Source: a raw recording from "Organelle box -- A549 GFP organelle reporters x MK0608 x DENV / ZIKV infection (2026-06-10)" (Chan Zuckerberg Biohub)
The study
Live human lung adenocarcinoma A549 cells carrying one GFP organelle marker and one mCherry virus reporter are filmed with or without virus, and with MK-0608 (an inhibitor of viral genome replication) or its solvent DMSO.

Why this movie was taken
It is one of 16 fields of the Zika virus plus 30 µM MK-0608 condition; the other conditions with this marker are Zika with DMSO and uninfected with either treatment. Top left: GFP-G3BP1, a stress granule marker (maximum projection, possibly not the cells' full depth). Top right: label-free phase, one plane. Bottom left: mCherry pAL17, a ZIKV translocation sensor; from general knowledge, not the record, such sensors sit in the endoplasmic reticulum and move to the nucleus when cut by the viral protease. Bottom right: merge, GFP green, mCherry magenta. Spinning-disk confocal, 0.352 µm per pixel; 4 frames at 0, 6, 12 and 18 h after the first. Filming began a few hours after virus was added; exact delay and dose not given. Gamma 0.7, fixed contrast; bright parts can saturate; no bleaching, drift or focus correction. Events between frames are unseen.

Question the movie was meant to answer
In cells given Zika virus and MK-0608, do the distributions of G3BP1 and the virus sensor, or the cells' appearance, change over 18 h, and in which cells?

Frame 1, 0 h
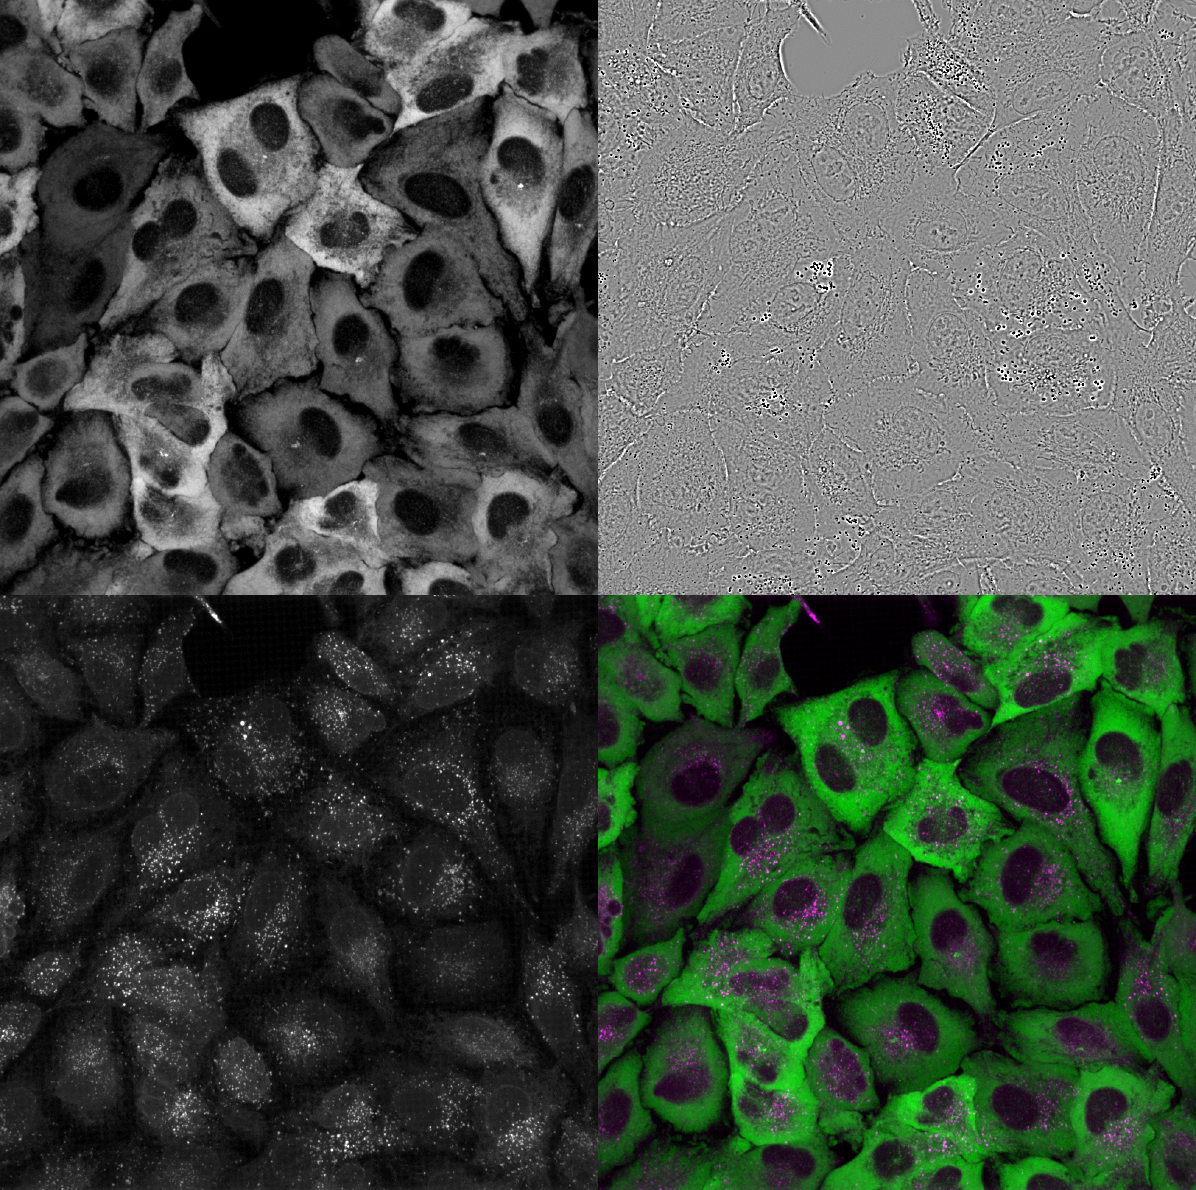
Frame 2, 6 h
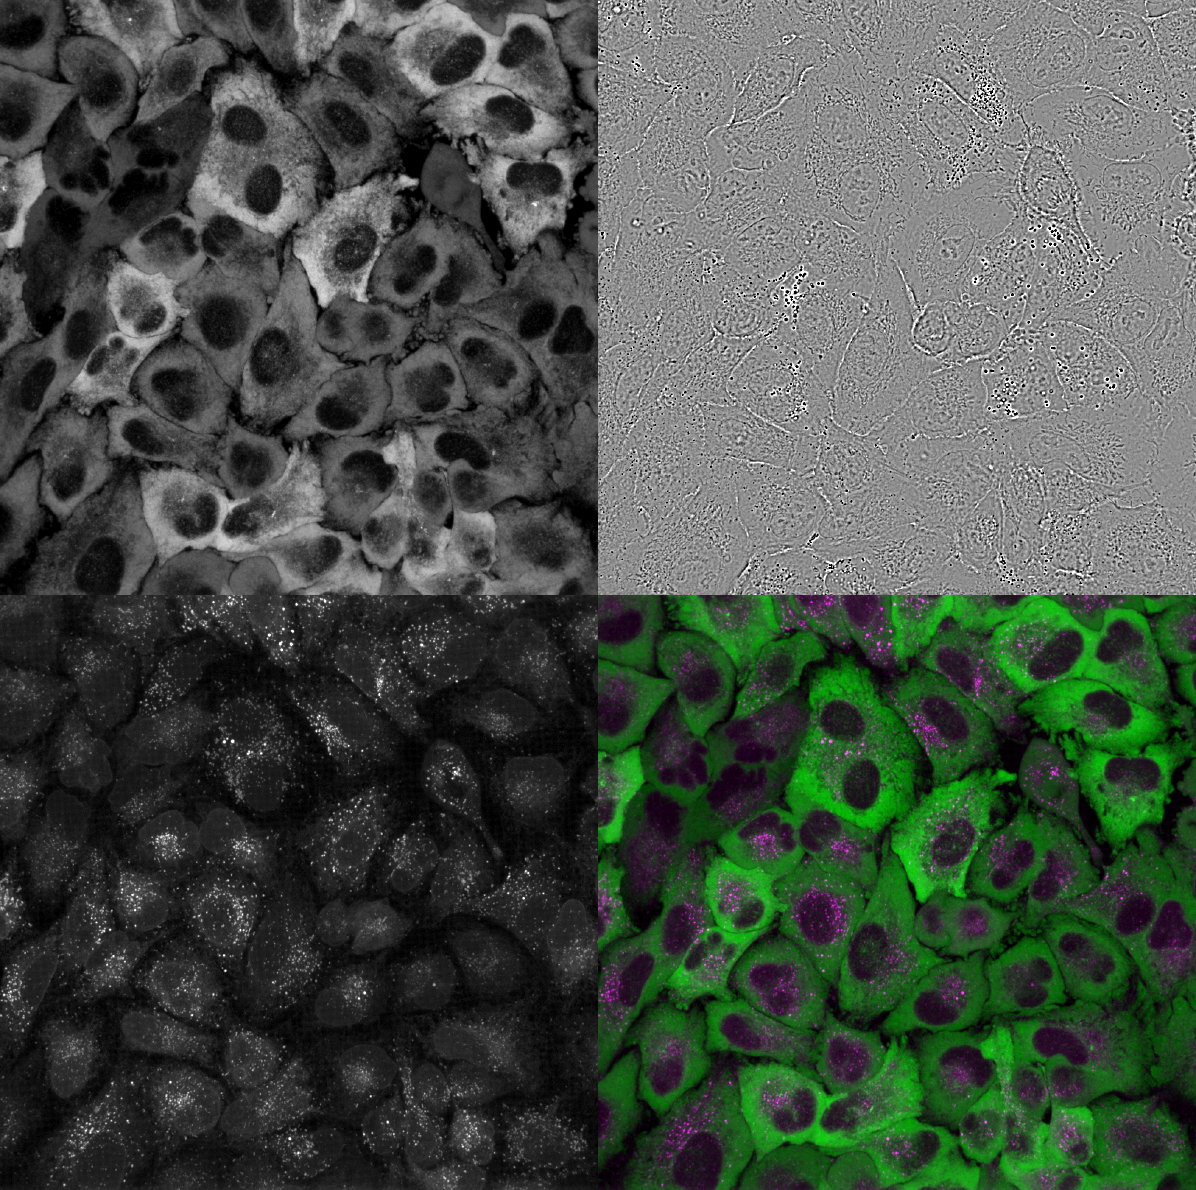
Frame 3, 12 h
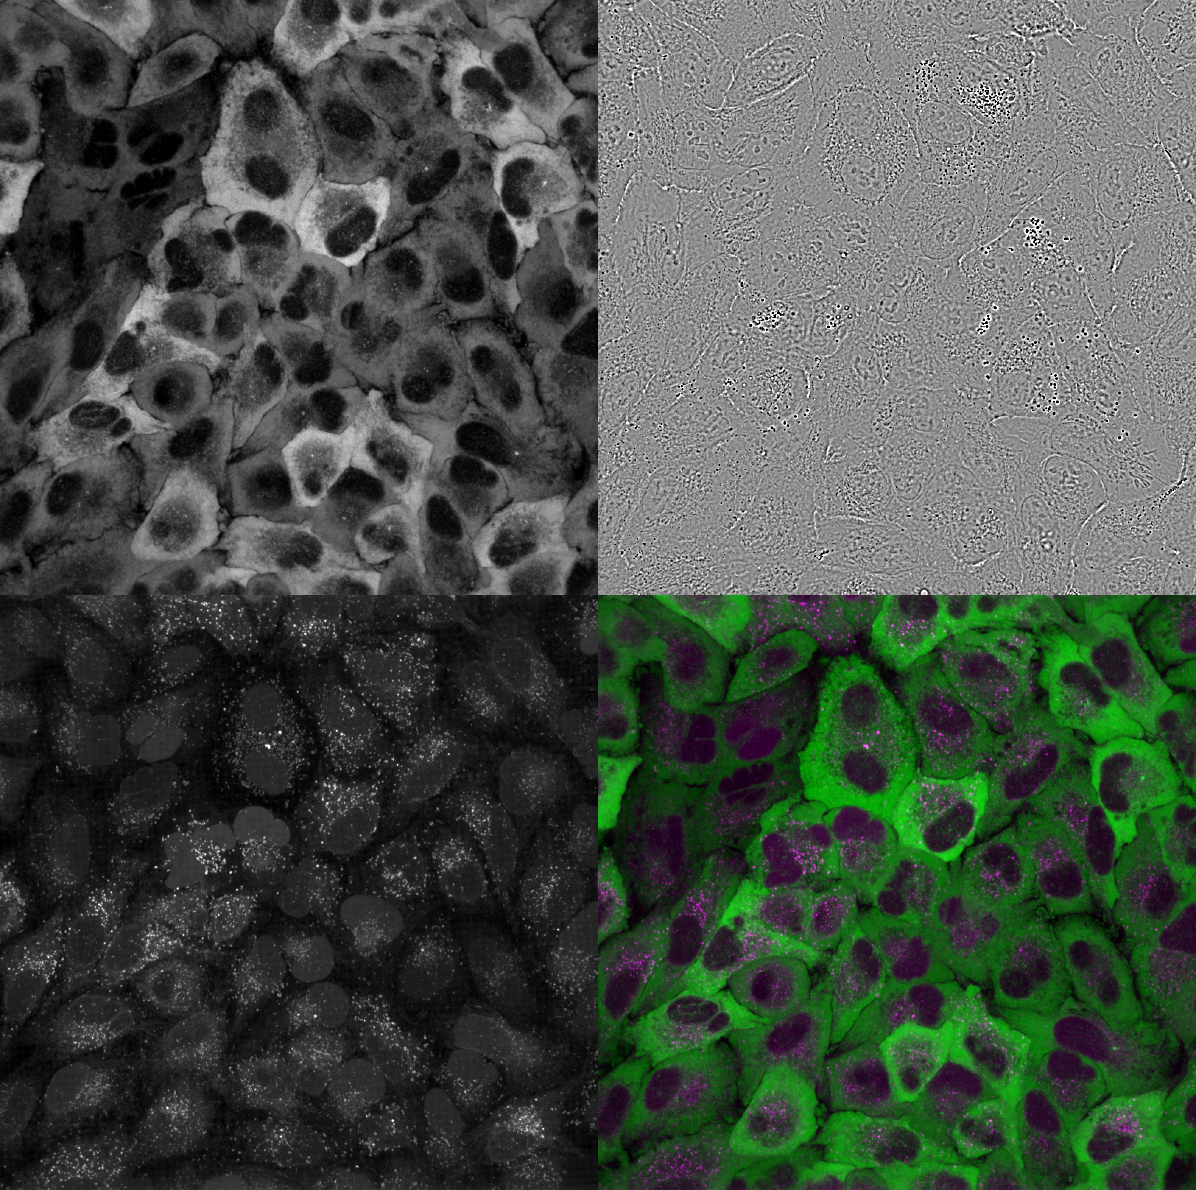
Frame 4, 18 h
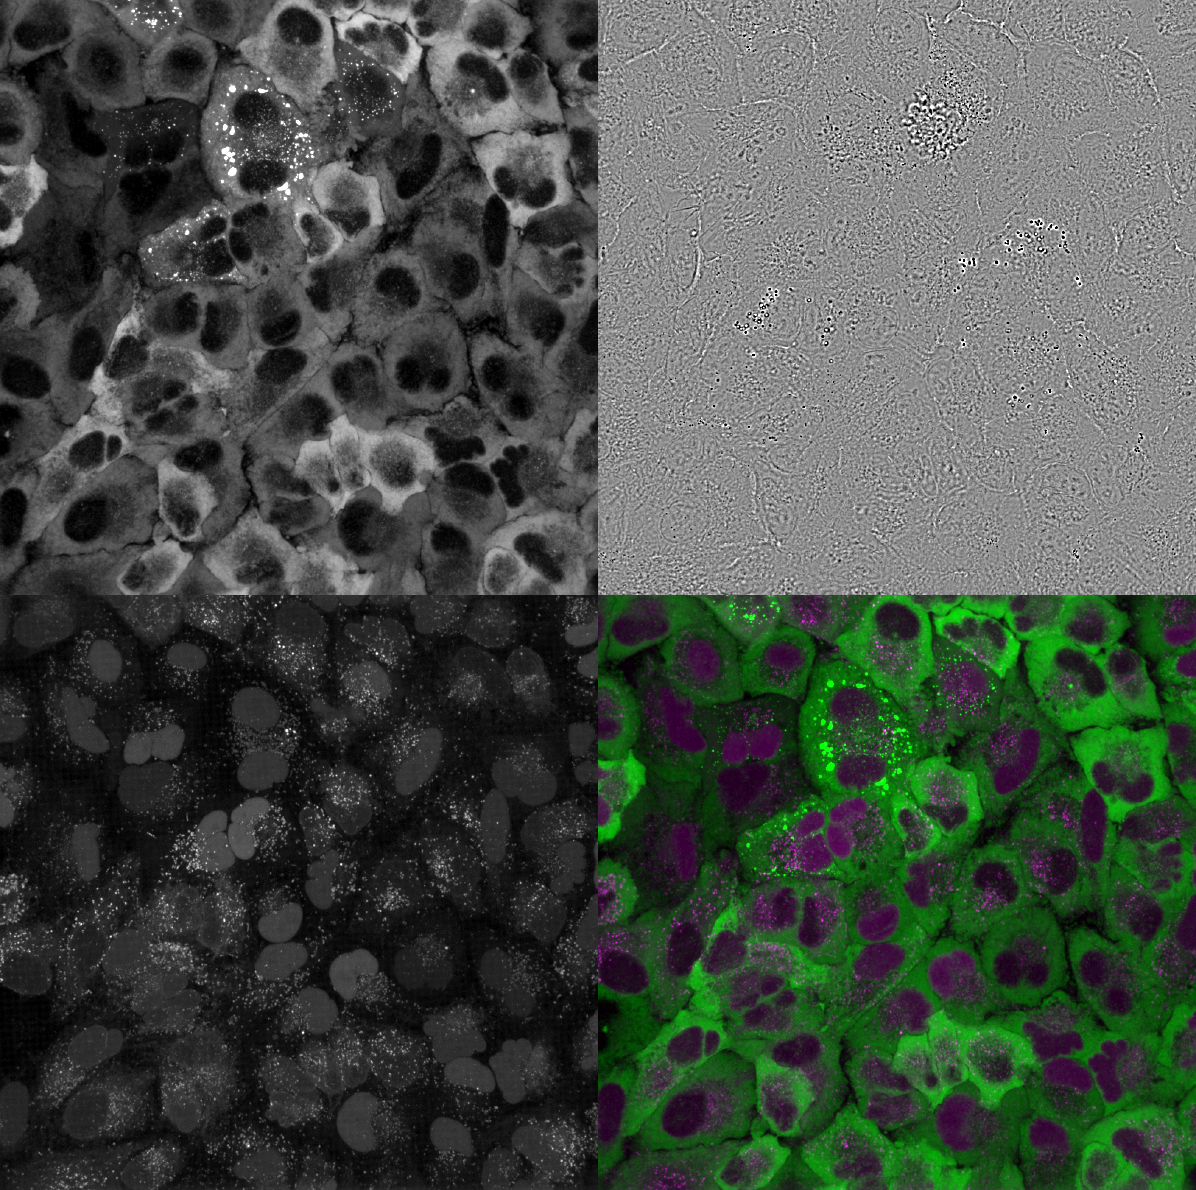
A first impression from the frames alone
Stress granules appear in a local cluster, after the sensor has already reached the nucleus. G3BP1 is diffuse in these cells at 12 h and condensed into many granules at 18 h. At least two of them already had mCherry-filled nuclei at 12 h. Most other sensor-positive cells stay smooth. The order suggests that protease activity comes first and that a second threshold, perhaps double-stranded RNA exposed to PKR, is crossed only in some cells. The clustering could mean a replication focus escaping the drug, shared lineage, or a signal from a dying neighbour.

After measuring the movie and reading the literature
Stress-marker clumps appear late in Zika-exposed cells
In one field of Zika-exposed lung cells given an antiviral, a stress-granule protein condensed into dots in five nearby cells between 12 and 18 hours; only two of the five had clearly shown the infection sensor in the nucleus beforehand, and infected cells without the drug made many more dots earlier.

The tests that would settle this were not possible: filming every few minutes, staining for double-stranded RNA or phospho-eIF2alpha, PKR-deficient cells, and clustering over all 16 fields. Frames are six hours apart, there is one well per condition, and no uninfected DMSO movie was opened.

What is seen: G3BP1 is smooth through 12 h and focal at 18 h in 5 of about 65 cells. Dense islands go 0, 0, 0, 4. In the binucleate cell the sampled cytoplasmic level dims while its mean is almost unchanged, as redistribution predicts. The same projection is used at every time, so it could not create the change, though it could misassign foci between overlapping cells.

The foci go with infection in the movies opened: 2 of 2 Zika+DMSO fields, 2 of 3 Zika+MK-0608 fields, 0 of 1 uninfected field. In one drug field, D6_0, sensor counts are no higher than in uninfected cells, so breakthrough is uneven. Delay by the drug is an inference.

The order is only partly supported. Of the five cells, two were clearly sensor-positive at 12 h (C, D), one is borderline (B), one gained both features in the same interval (E), and one keeps its sensor in the cytoplasm while focal (A), but A is cut by the image edge. In D6_10 the only granule cell has an unremarkable nuclear signal while the neighbour with the brightest nucleus is smooth. Against a reversed order, two of four early DMSO granule cells meet the sensor criterion in the same frame; a third that I took as a counterexample by eye does not hold up. The automatic table also shows foci enriched among sensor-positive objects. Yet 26 of 30 sensor-positive cells in the main field are smooth, so sensor entry is not enough by itself.

The cluster is tighter than random relabelling (p=0.017), but was tested after being noticed in one field. A blebbing cell touches two of the five at 18 h. Focus, lineage, dying neighbour and chance remain open.

Mechanism is untested. PKR is plausible (PMC10653888 abstract). In A549, double-stranded RNA can instead give small RNase L-dependent G3BP1 bodies (PMC7008361, opened), so 'stress granule' is provisional.

No paper accompanies the data. The nearest opened paper by virus, PMC5225315, already mentions SG-like foci in Zika-infected cells; PMC5531678 found none without added stress. Left as new is only the mismatch between a live protease readout and G3BP1 in the same cells, on few cells.

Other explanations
1. Fixed order (sensor always first) versus variable order. Main: 2 clear, 1 borderline, 1 unresolved, 1 apparently contrary. D6_10: granule cell nuclear level 13-14, ratio 1.5 (automatic) or about 2.0-2.3 (discs off puncta); its neighbour with the brightest nucleus (67) is smooth. DMSO at 6 h, four granule cells: two meet the sensor criterion in the same frame (g3 27.0, ratio 2.93; C6_12 22.8, 2.96), against a reversed order; g1 has ratio 4.4-5.6 with level 14-18, near the field median; g2 has ratio 2.1 and its smooth neighbour 1.99, so the contrast I saw by eye there is not borne out. Variable order 0.45; sensor normally first but imperfectly detected 0.45.

2. RNase L-dependent bodies in at least some cells. For: parental A549 given poly(I:C) make these, not canonical granules (PMC7008361); foci in C and E are small and round. Against: B has large irregular foci. No second marker. 0.4.

3. Dying neighbour. For: F adjoins B and E. Against: no obvious dying cell beside the D6_10 granule cell; F may only be another infected cell. 0.15.

4. Shared lineage alone. D and its smooth neighbour may be sisters, but division was unseen. 0.1.

5. Local infection focus 0.35; chance in a chosen field 0.35. Sensor-positive smooth cells are spread across the field.

6. Drug toxicity or light damage 0.05: 0 of 1 uninfected drug field shows foci. Overexpression: dim C and E condense and many bright cells do not.

7. Display or projection artefact below 0.02 for the presence of foci: same maximum projection at every time, and single cells change. It could hide foci outside its depth, overlay foci from an overlapping cell, or mix perinuclear and nuclear sensor, so it does affect assignments and ratios.

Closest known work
Nearest by virus: PMC5225315 (opened at passages). Huh7; no granules in DENV-infected cells in that work, arsenite granules inhibited by DENV/ZIKV, a legend on 'SG-like foci in ZIKV-infected cells', and mention of earlier few sporadically oscillating granules with DENV. Differs: cell line, fixed ZIKV images, no protease sensor, no MK-0608 in the passages read.

Nearest by cell and marker: PMC7008361 (opened at passages). A549, G3BP1, poly(I:C), live imaging; RNase L bodies distinct from granules. No Zika in the passages read.

PMC5531678 (opened at passages): 0% ZIKV-infected and 0.61% mock cells with granules without added stress at 24 h; the foci here contrast with that, in another cell line with tagged G3BP1.

PMC13497286 (opened at passages): live G3BP1 kinetics for MHV and SFV.

PMC6613768 (opened at passages): fewer granules in ZIKV-infected Huh7.

PMC10653888 (opened, a check, only reference-list matches; abstract): PKR-dependent eIF2alpha phosphorylation in DENV/ZIKV.

PMC5533921 (Hou et al.) could not be opened. Abstracts only: PMC9640912 (protease-cleaved DENV reporter), PMC11236161 (ZIKV NS2B inhibits granules).

Left as new: only the pairing of a live Zika protease readout with G3BP1 in the same cells, with its cell-to-cell mismatch.

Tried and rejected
Low-threshold foci gave 77-215 'spots' in frames with no obvious granule cells, from perinuclear texture. The 2.2x island count is 0 in the uninfected field and 15-19 in DMSO at 12-18 h, but gives 2 false islands in D6_0 at 0 h and 1 in C6_14 at 0 h.

The automatic sensor-by-foci table assigns foci to adjoining nuclei and includes false nuclei in gaps; it shows a positive association, reported, but not order. It scores the D6_10 granule cell as foci-negative, so it also misses cells.

The sensor criterion checks objects positive per uninfected frame. Disc measurements for B at 0 and 6 h missed the nuclei and were replaced. B's two nuclei at 6 h gave 1.1 and 2.7, which shows how noisy the ratio is.

My earlier reading of DMSO cell g2 as a counterexample is withdrawn: ratios 2.1 and 1.99. A is downgraded because it is cut by the edge. Only 3 of 16 drug fields were seen.

